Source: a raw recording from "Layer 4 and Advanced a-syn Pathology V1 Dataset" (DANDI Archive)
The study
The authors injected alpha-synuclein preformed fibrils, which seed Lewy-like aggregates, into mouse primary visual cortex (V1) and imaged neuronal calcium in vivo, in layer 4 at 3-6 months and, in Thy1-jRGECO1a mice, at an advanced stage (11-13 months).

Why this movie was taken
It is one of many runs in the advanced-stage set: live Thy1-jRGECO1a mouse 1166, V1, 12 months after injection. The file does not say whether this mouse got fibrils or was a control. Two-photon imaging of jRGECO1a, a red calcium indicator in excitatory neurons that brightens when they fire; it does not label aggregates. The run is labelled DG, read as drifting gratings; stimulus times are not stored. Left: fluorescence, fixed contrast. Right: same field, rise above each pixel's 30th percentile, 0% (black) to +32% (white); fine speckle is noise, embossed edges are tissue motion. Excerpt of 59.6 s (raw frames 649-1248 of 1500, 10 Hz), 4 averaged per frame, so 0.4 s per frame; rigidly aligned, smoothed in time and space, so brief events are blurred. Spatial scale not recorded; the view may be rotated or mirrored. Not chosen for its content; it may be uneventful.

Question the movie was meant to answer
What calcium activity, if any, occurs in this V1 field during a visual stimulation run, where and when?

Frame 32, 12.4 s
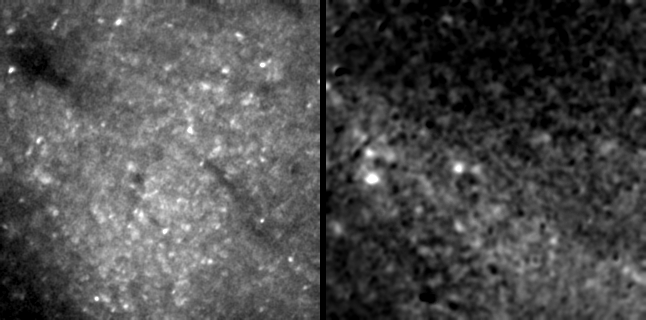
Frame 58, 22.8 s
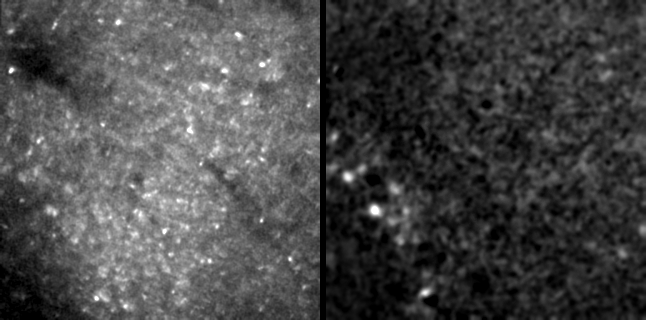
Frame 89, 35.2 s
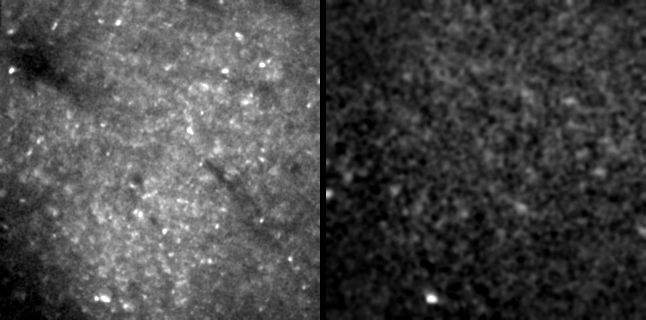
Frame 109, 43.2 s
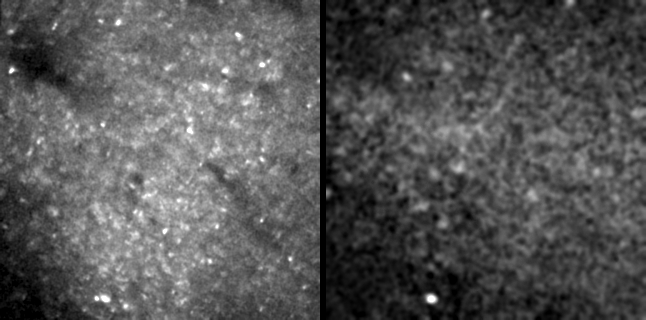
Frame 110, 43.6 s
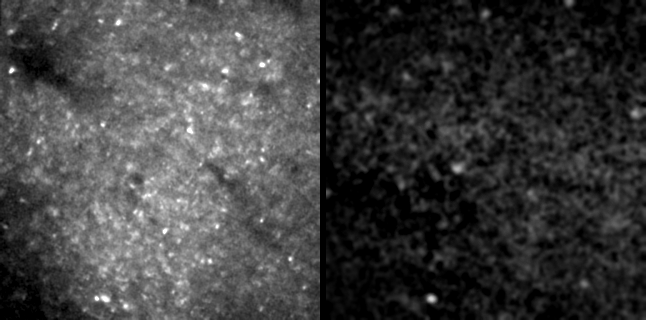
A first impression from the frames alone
The set of active sites partly repeats after about 32 s, which is eight neuropil cycles. Seen: the active map at 11.6 s partly returns at 43.2-44.0 s. The same spot left of centre is lit, and both times it outlasts the neuropil. A right-edge spot, a right-of-centre spot and a fainter lower-left spot also appear to match. The lower member of the left-hand pair is strong at 15.2 s and again near 47.2-47.6 s. A short-lived oblique band with small sites appears at 20.8-21.2 s and again at 53.6-54.0 s. Inference: a fixed list of eight stimuli, one per 4 s cycle, would make tuned neurites return every 32 s, so the rotating active set would be tuning rather than random turnover. The notes treated local sites as unlocked because they tested only the 4 s cycle. Caution: the match was found after the fact, only two passes fit in the excerpt, and some events do not return (the lower-left leader at 22.8 s is not back at 54.8 s). Stimulus order may be random.

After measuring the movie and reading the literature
One activity pattern returns after 32 seconds
In this mouse visual cortex movie one moment of activity reappears at several of the same spots 32 seconds later, but only 4 of 70 frames find their best match at that delay, so a fixed list of eight visual stimuli is possible but not shown.

Tests first. The decisive ones, the stimulus log and all 1500 raw frames, could not be run. Those that could be run did not establish a 32 s cycle in this clip, and the second run of the same mouse came out against it.

Neurons in visual cortex often prefer one grating direction, so a fixed list of gratings should bring the same bright spots back once per list. The first reader saw spots at 11-12 s return at 43-44 s and proposed eight stimuli, one every 4 s.

The 4 s rhythm is seen in 5 of 5 grating runs and not in the single spontaneous run. That it is the stimulus clock is an inference, though a likely one.

One match is also seen. With local background removed, the map at 11.2 s is most like the map at 43.2 s, 32.0 s later. In all, 4 of 70 frames, from two moments, have their best match at 32 s, and none at eight other lags. Of eight named sites, two have their best lag at 32 s, one with a weak second event; two more rank in the top four; three do not return at that lag. The oblique band does not match at fine scale, and the maps at 12.0-13.2 s resemble the start of the clip instead.

Across the clip, the typical 32 s partner ranks 58 of about 130, no better than at 24 or 40 s. The excess over 28 and 36 s gives p 0.12, from 0.009 to 0.25 in other versions. Coincident events at the same site are 5 against 3.0 expected. These tests are weak: injected repeats were detected in only 23-35% of trials at the larger size. A miss is therefore inconclusive.

Of four other grating runs, only 619, from mouse 1223, shows a 32 s excess (p 0.001 to 0.016 in some tests, 0.06 or more in others), and none of its 70 frames has its best match there. 529 and 487 show none; 495 is uninformative. The spontaneous run gave p 0.027 and 0.048 in two versions.

Averaging and smoothing cannot create a 32 s echo, but a 59.6 s excerpt cannot tell a cycle from one return. I put the fixed list of eight at about 35%, level with a shuffled order and somewhat above coincidence.

If true it would be ordinary: tuned responses to eight directions in Thy1-jRGECO1a V1 cells are published (PMC6181368), as are reliable, direction-informative neuropil responses (PMC5519560). Nothing new in kind remains. The record does not say whether this mouse received fibrils, so nothing here bears on pathology.

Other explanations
1. Shuffled stimulus order with the same or a similar stimulus happening to fall 32 s apart: predicts a single strong match and no consistent lag. Fits 529, 487 and most frames here; fits 619 less well. Untested without the log. About 35%.
2. Selected coincidence between reactivating bright sites: 5 coincidences against 3.0 expected among 47 event sites, some named sites better at 44.0 s, reader chose the match after seeing it. Against: in this movie 4 of 70 frames have their best match at 32 s and 0 at each of eight other lags. About 25%.
3. Shared arousal or a global surge: the two cycles are the two largest field rises in this clip (10.0% and 10.6%). Local background removal leaves the match, but a surge in the same excitable sites is not excluded. About 5% as sole cause.
4. Motion or focus: embossed edges near 12.0-12.4 s (frames 31-32); estimated residual shift under 0.4 px, and the match is in frames 29-30 and 109-110. Focus change was not measured separately. Under 5%.
5. Processing: the four-frame averaging, 1-2-1 smoothing and alignment act over about 1 s and cannot place an echo at 32 s. The 59.6 s excerpt, however, can make a one-off match look periodic, since it holds fewer than two 32 s passes. My own detrending raised mid-range lags, including in the spontaneous run, so lag 8 was compared with lags 7 and 9. Optical plane and depth are unrecorded, so small spots may be cells or neurites.

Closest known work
PMC6181368 (opened) is nearest: Thy1-jRGECO1a mice, V1, gratings in eight directions, subsets of layer 2/3 cells with tuned responses repeated over trials. Same indicator and the ordinary explanation; differs in being anaesthetised, without fibrils, with known stimulus times.
PMC5519560 (opened): neuropil in layer 2/3 of mouse V1 responds reliably to repeated moving gratings and carries direction information. Differs in indicators (OGB, GCaMP6s) and has no 32 s lag analysis in the passages I read.
PMC8643497 (opened): fibril-seeded mice, two-photon imaging in somatosensory cortex, raised activity and synchrony; no gratings.
PMC8918919 (not opened; abstract): selectivity of LPN axons in mouse V1.
Left as new: nothing in kind. Only the particular 32 s match in this file.

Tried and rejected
Whole-map correlation after removing the field mean, a quartic trend and the 4 s mean: rejected because detrending raised lags 5-7 in all runs, the spontaneous one included. Running-mean filtered sites: same bias, and in 529 and 487 many picked sites lay on dark edges; replaced by trough-to-trough baselines. Comparing cycle-similarity matrices between runs at matched raw frame numbers: 527 against 529 r 0.24, p 0.026 at one scale of three, but 527 against the spontaneous run r 0.47, p below 0.001, so not specific; against 487 and 495 there was no match. Cycle amplitudes at lag 8: r 0.68 here over six pairs, but -0.25 in 529, 0.02 in 619, 0.59 in 487. The first positive control added repeats on top of the real data and so overstated sensitivity; a check replaced it with cycle-shuffled data and showed low power. Other unexplained lags also appeared, for example lag 3 in 529 (z 2.9) and lag 1 in 487 (z 2.4), as expected from many lags tested. Registration of fields between runs failed (a check error) and was not pursued.

